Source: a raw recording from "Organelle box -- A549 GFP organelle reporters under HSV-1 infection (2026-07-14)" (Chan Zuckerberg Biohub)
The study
Live A549 human lung adenocarcinoma cells, each well carrying one GFP-tagged organelle marker, are left uninfected or infected with mCherry-tagged herpes simplex virus 1 (HSV-1) at MOI 3 and imaged by spinning-disk confocal every 3 h.

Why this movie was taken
It is one of 18 uninfected control fields (wells A4, B4) for the MAP1LC3B marker, to compare with 32 infected fields (wells C4, D4). It was not chosen for what it shows and may be uneventful. Four panels show one field: top left, GFP-MAP1LC3B (autophagosome marker), maximum projection that may not span the whole cell depth; top right, label-free phase, one plane; bottom left, viral mCherry channel, one plane (no virus added here); bottom right, Hoechst (DNA), one plane. Seven frames, at 0, 3, 6, 9, 12, 15 and 18 h after virus was added to the infected wells; 0.351 µm per pixel. Cells can move, divide or detach unseen between frames. Fluorescence is shown at fixed contrast with gamma 0.7, and bright parts can saturate. Bleaching, drift and focus are uncorrected. Fields of one well may overlap and are not independent replicates.

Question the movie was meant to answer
Without virus, do the MAP1LC3B signal, cell shape, cell number and nuclei change over 18 h, and if so how?

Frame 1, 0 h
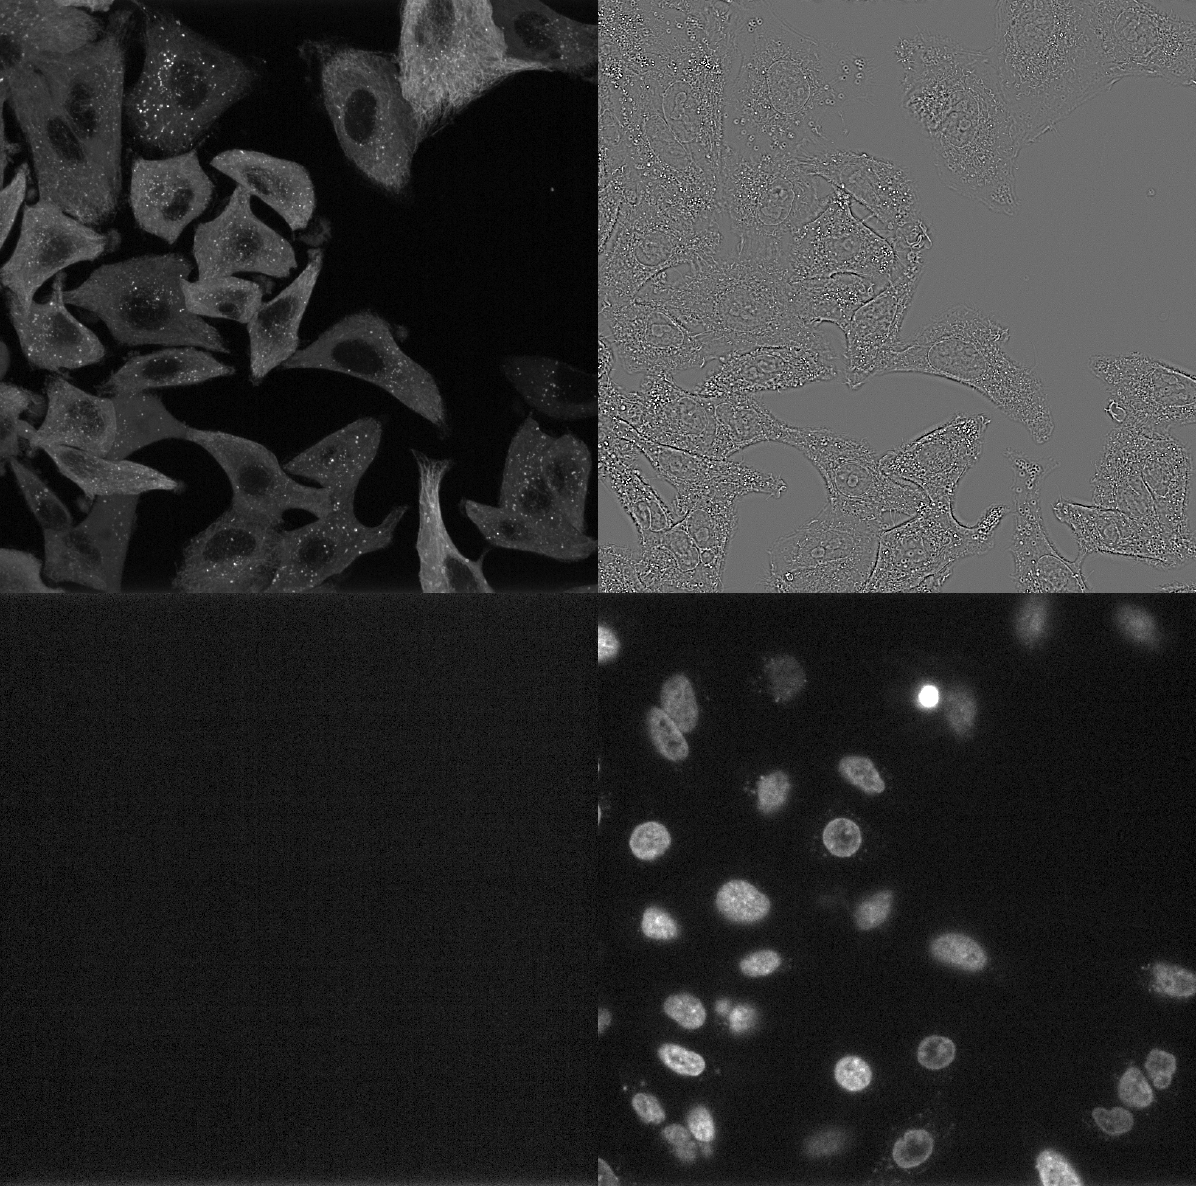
These A549 lung adenocarcinoma cells are reporting on autophagy, the pathway that encloses cytoplasm in autophagosomes and delivers it to lysosomes. In other work, soluble MAP1LC3B is diffuse, and its lipidated form attaches to autophagosome membranes and appears as puncta. Puncta count reflects formation minus clearance, so it cannot give flux by itself. The infected wells ask whether HSV-1 shifts this balance; these uninfected cells supply the baseline, and their mCherry channel is blank as expected.

At 0 h the cells are adherent and spread over about half the substrate, leaving room to migrate or divide into. Most GFP-MAP1LC3B is diffuse in the cytoplasm and weaker over nuclei, with puncta that suggest basal autophagy. Cells differ widely: one near the top is rich in puncta, while two bright cells show fibrous signal, perhaps reporter along the cytoskeleton, since LC3 can bind microtubules. Two others carry smooth signal that fills the nucleus as evenly as the cytoplasm, with few puncta. Free GFP spreads this evenly in other cells (PMC2843706), so their reporter may be partly cleaved or poorly lipidated, which is a guess.

Nearly all nuclei are round or oval with interphase chromatin, and no clear mitotic figure is visible; the dimmest, blurred ones probably lie outside the Hoechst plane. One small, saturated DNA body beside a faint nucleus, where phase shows a granular clump, is probably a condensed dead-cell remnant on or inside a living neighbour. Some death therefore occurs without virus.

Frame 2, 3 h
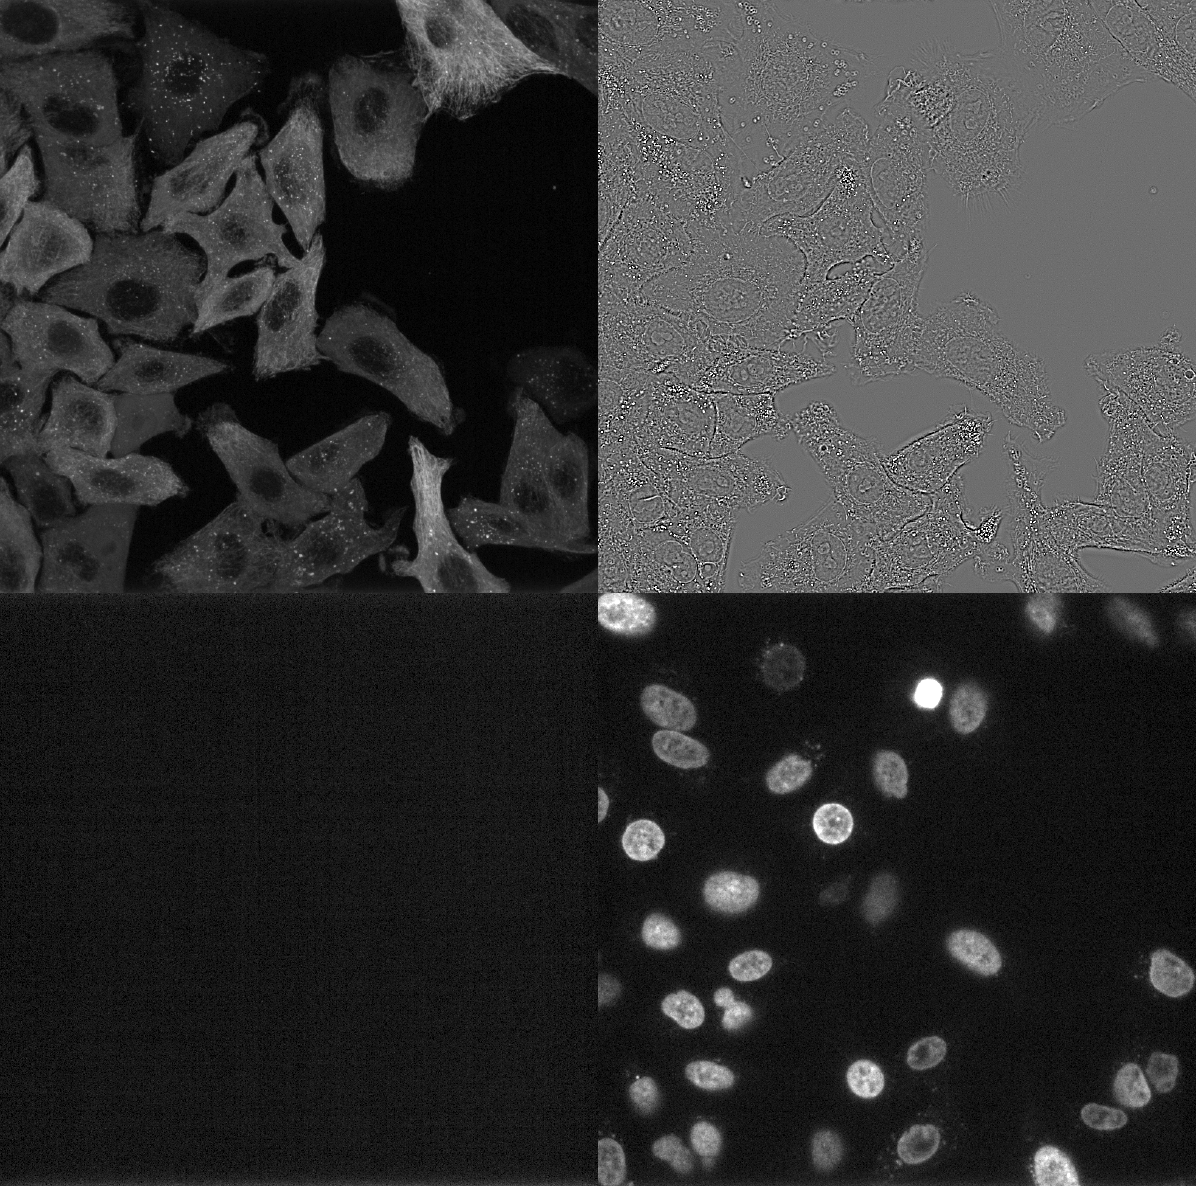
The cells stay alive and motile, remodelling their edges without dividing visibly, and cover about 63% of the field, up from 55%. In the central cluster, two neighbours have shifted and stretched into longer shapes, and the cell below them has broadened at its lower end. The cell beside the large gap now shows fine protrusions, probably retraction fibres or filopodia, along its lower edge. Such reshaping probably reflects actin-driven protrusion and turnover of adhesions.

Bright MAP1LC3B puncta per cell area have fallen by roughly a quarter to 40% across the field, while the diffuse signal is unchanged, so bleaching alone does not explain the loss. Autophagosomes may be clearing faster than they form, perhaps as cells settle after handling, though a slight focus change could contribute. The punctate cell near the top loses few puncta in number, but they are dimmer and cluster more tightly around its nucleus.

Nuclei remain in interphase; one has moved further in from the edge, and a lobed nucleus with a small attached or adjacent body persists. The condensed remnant still sits beside its neighbour, whose nucleus has sharpened as focus changed. The top punctate cell's nucleus is now sharply outlined yet still dim, so defocus alone does not explain its weak Hoechst signal, as I suggested earlier for dim nuclei.

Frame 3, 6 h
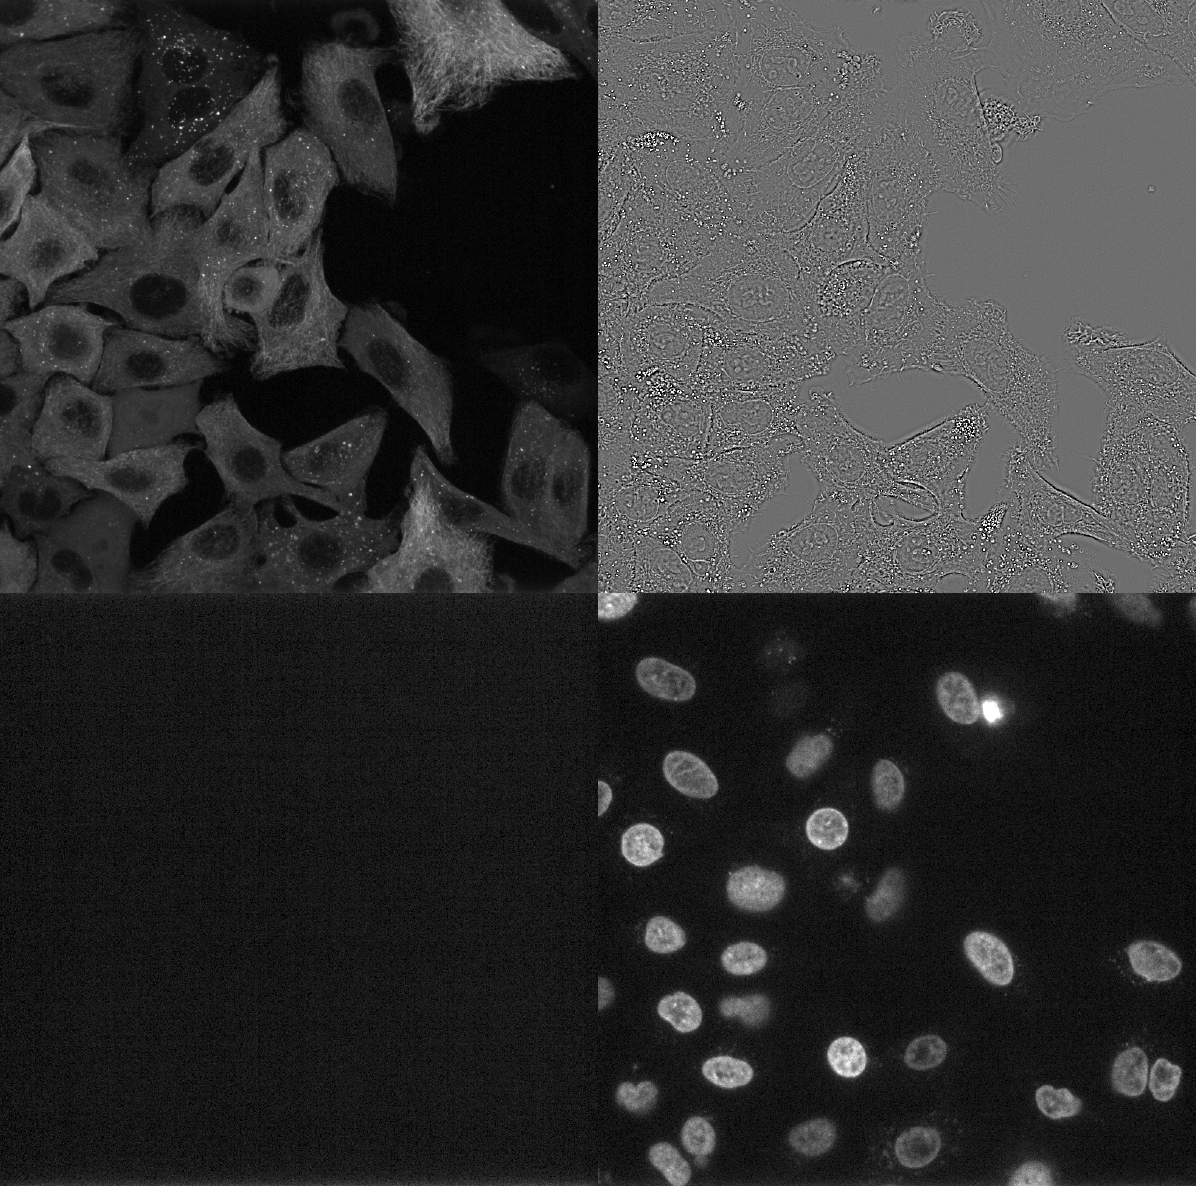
The monolayer keeps rearranging and now covers about two thirds of the field: two neighbours at the upper left have moved their nuclei apart, the central cells have closed most of their gaps, and the fibrous cell at the bottom has changed from a narrow strip to a broad spread. One small central cell, polygonal and spread until 3 h, has pulled in and rounded beneath or against its spreading neighbour. Its DNA, now faint and speckled, was already weak in the Hoechst plane when it was spread, so this could be crowding, early death or mitotic rounding.

The top punctate cell has kept a similar number of MAP1LC3B puncta since 0 h, although elsewhere bright puncta have thinned a little further. Its diffuse signal has dropped by about a third since 0 h, more than in the field as a whole. Two nuclear shadows now lie where one nucleus stood at 3 h, within an outline no larger than before. Both are weak in Hoechst and together hold about as much in-plane signal as the single nucleus did. Division of the nucleus without separation of the daughters would fit; an overlapping neighbour remains possible.

The condensed remnant now sits across its host's nucleus, its granular clump overhanging the open edge, which favours attachment outside over engulfment. No mitotic figure is visible.

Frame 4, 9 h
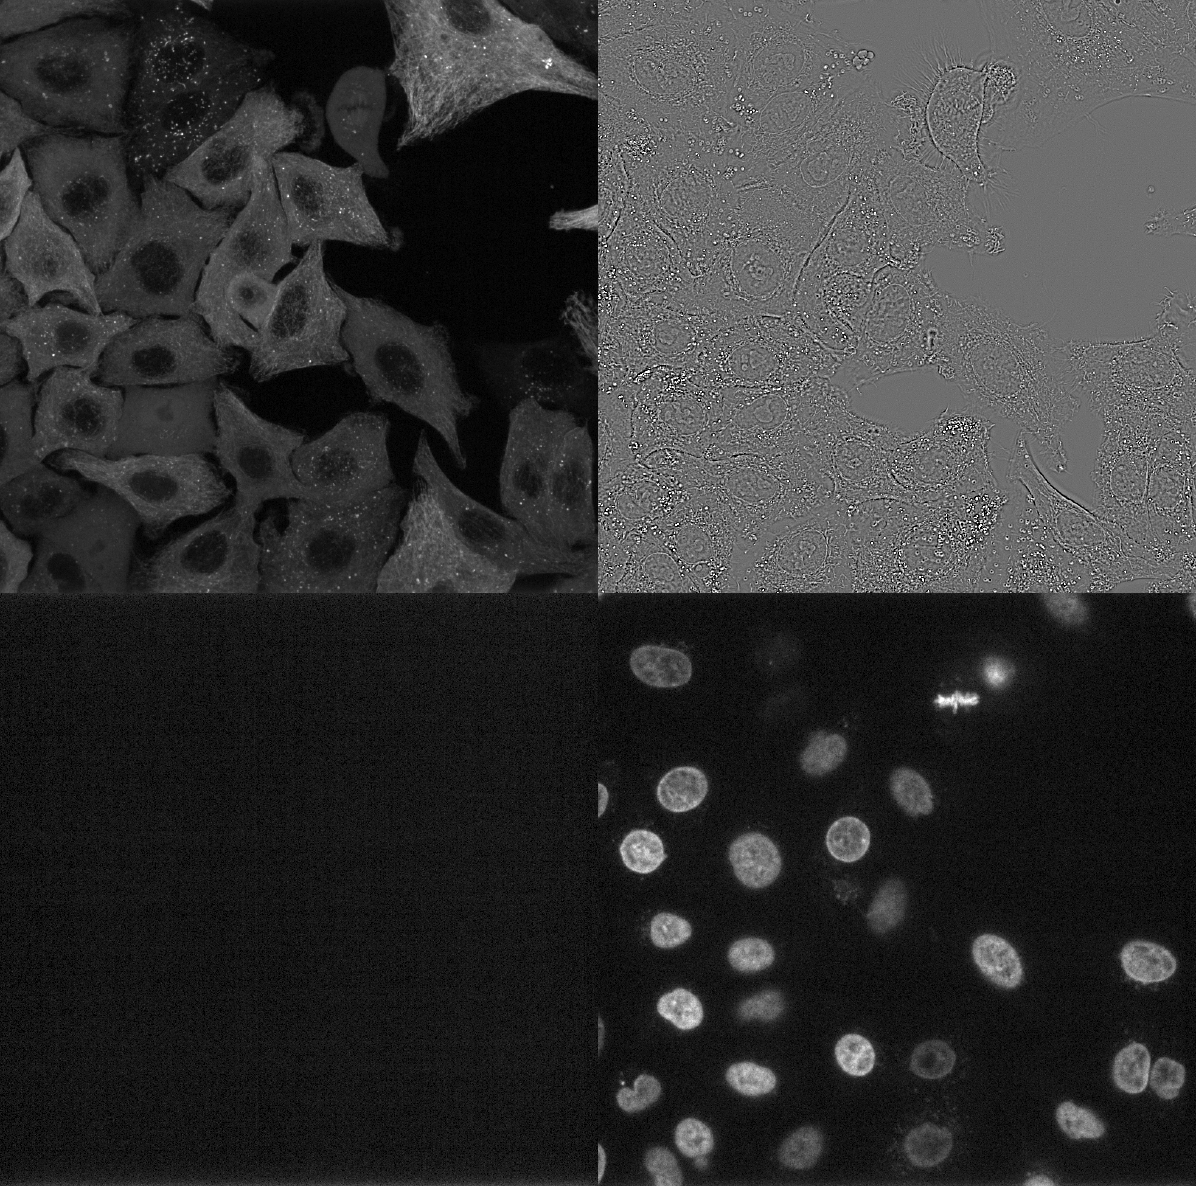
One cell has entered mitosis, the first clear division in this field. The host of the condensed remnant, in interphase at 6 h, now has its chromosomes aligned in a compact metaphase plate seen edge-on, with a small central projection that could be a chromosome arm. Its nuclear shadow is gone as MAP1LC3B spreads diffusely through the cell, consistent with nuclear envelope breakdown. The cell has narrowed, leaving fine retraction fibres that probably keep it anchored. It shows few puncta; in other cells autophagosome synthesis is repressed at mitotic entry (PMC7138195), but this cell already had few at 6 h. Across the field, the earlier fall in bright puncta has levelled off.

The remnant remains at the cell's edge, blurred and less bright, perhaps because it left the Hoechst plane. The small central cell stays rounded, with speckled DNA and no division, making mitotic rounding, which I considered at 6 h, unlikely. Its cytoplasm still holds bright GFP around a nuclear shadow, so its membrane is probably intact; a crowded, stressed or partly enclosed cell fits better than a lysed one.

Elsewhere, cells keep spreading into gaps. The top punctate cell retains puncta around two nuclear shadows within one outline, favouring a binucleate cell.

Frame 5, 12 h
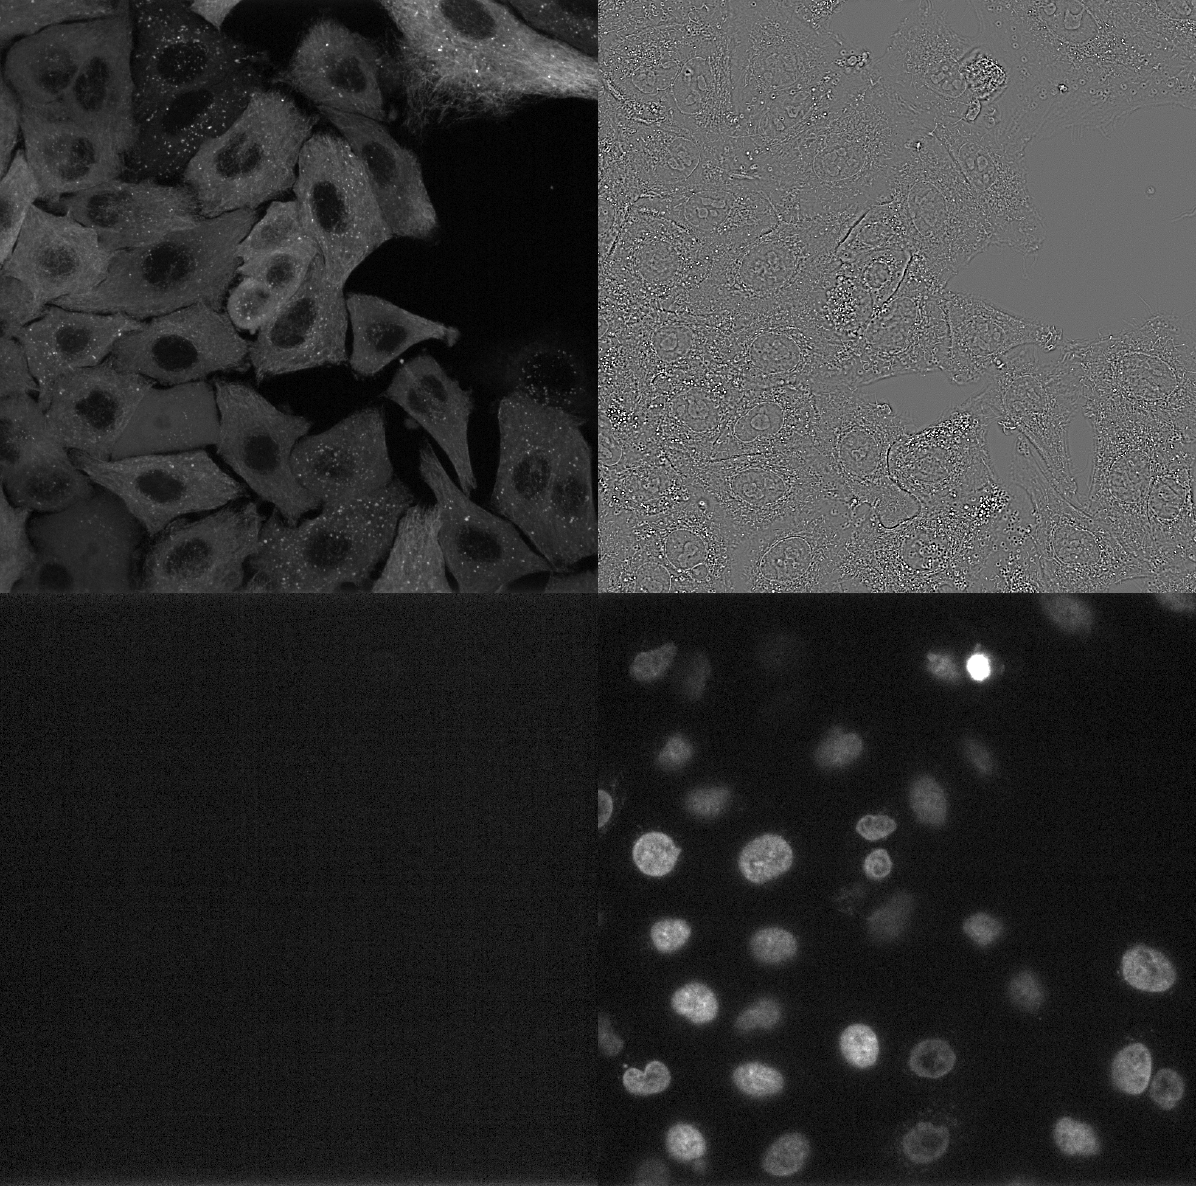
The population is now growing: the metaphase cell has completed mitosis, and its two daughters lie along the axis perpendicular to the former plate, flattened and with re-formed nuclei. Up to four neighbours probably divided unseen, since single interphase nuclei have been replaced by close pairs of smaller ones at the gap edge, in the central cluster and twice at the upper left. The last two are less certain, because movement or overlap could contribute. With A549's doubling time near 22 h (PMC1368995), 35 nuclei would give about three divisions in 3 h. Five, after 9 h with almost none, could be a catch-up burst after handling or chance.

Most new nuclei look dim in Hoechst. Each holds half the parent's DNA but in a smaller nucleus, and the dimming exceeds that of undivided neighbours, so height relative to the focal plane or dye uptake probably contributes. The daughters at the gap edge spread into open substrate, while the central pair stays compact among neighbours.

MAP1LC3B remains mostly diffuse in the daughters, with some puncta, so division brings no obvious autophagosome build-up. The condensed remnant, saturated again, now rides on one daughter, supporting a focus explanation for its 9 h dimming.

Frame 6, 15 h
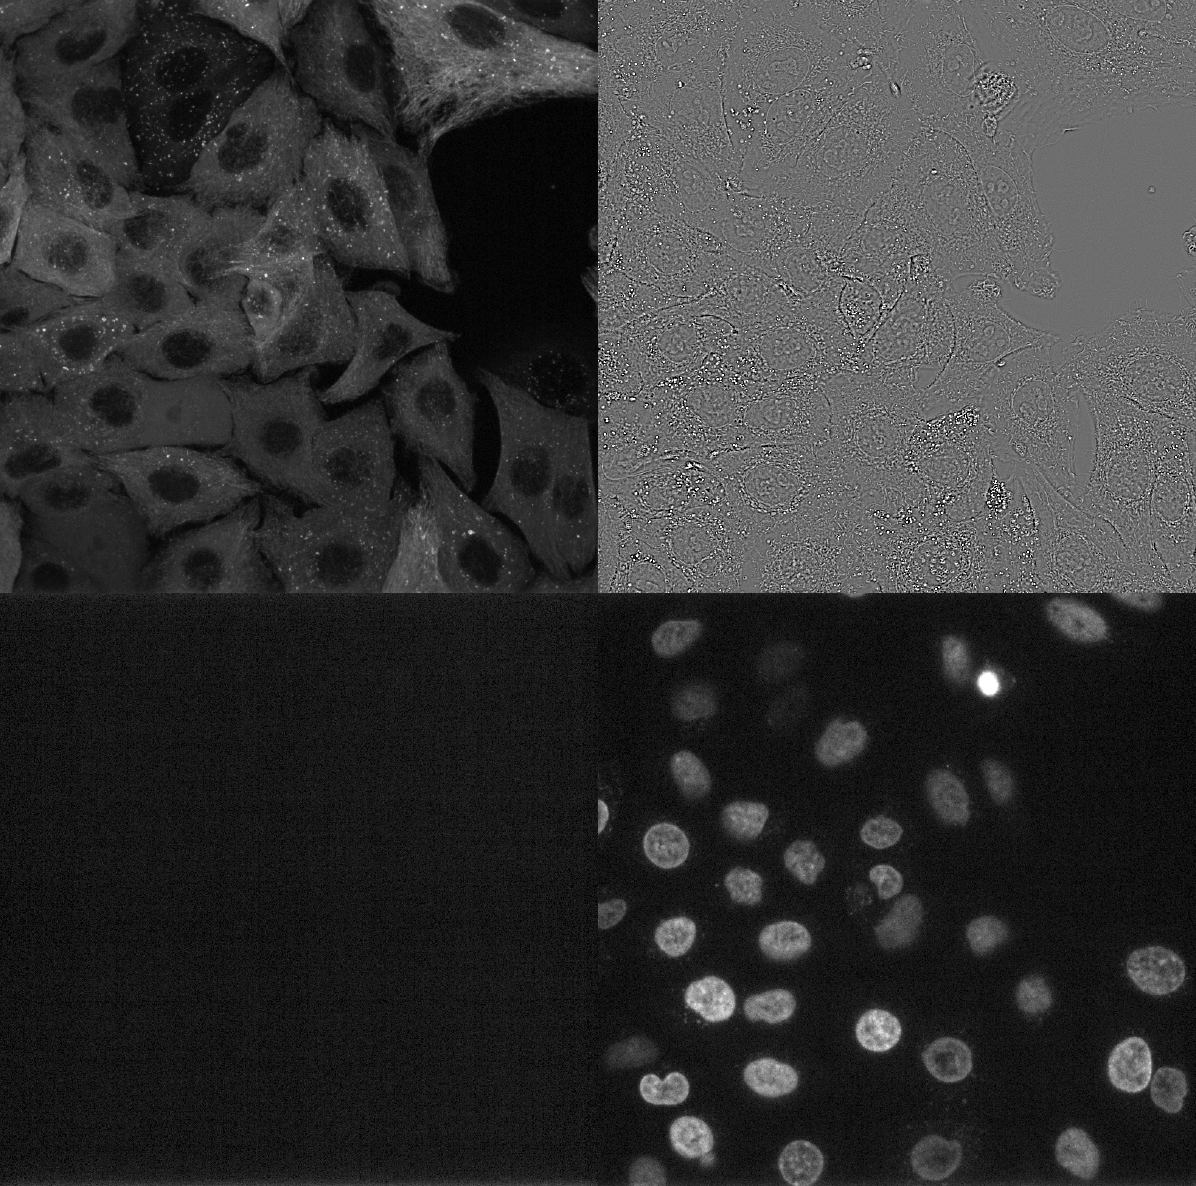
The cells continue cycling. A large, bright interphase nucleus left of the central cluster, probably in G2 at 12 h, has been replaced by two smaller nuclei in neighbouring outlines, so that cell probably divided unseen. Both new nuclei already have interphase chromatin, and I see no mitotic figure.

The earlier pairs behave like post-mitotic sisters. The central pair's nuclei have enlarged, as expected when G1 chromatin decondenses, and both upper-left pairs have moved apart, which strengthens the case that they were divisions. The top punctate cell instead keeps two weakly stained nuclei in one outline, still favouring a binucleate cell. The gap-edge cells have spread further into open substrate, and cells below the cluster have nearly closed their internal gap.

MAP1LC3B puncta are brighter in one left-hand cell but fewer in a bottom one, suggesting that cells fluctuate independently, though focus may contribute. The small central body persists with speckled DNA, its neighbour's nucleus indented beside it, consistent with enclosure. The condensed remnant also persists.

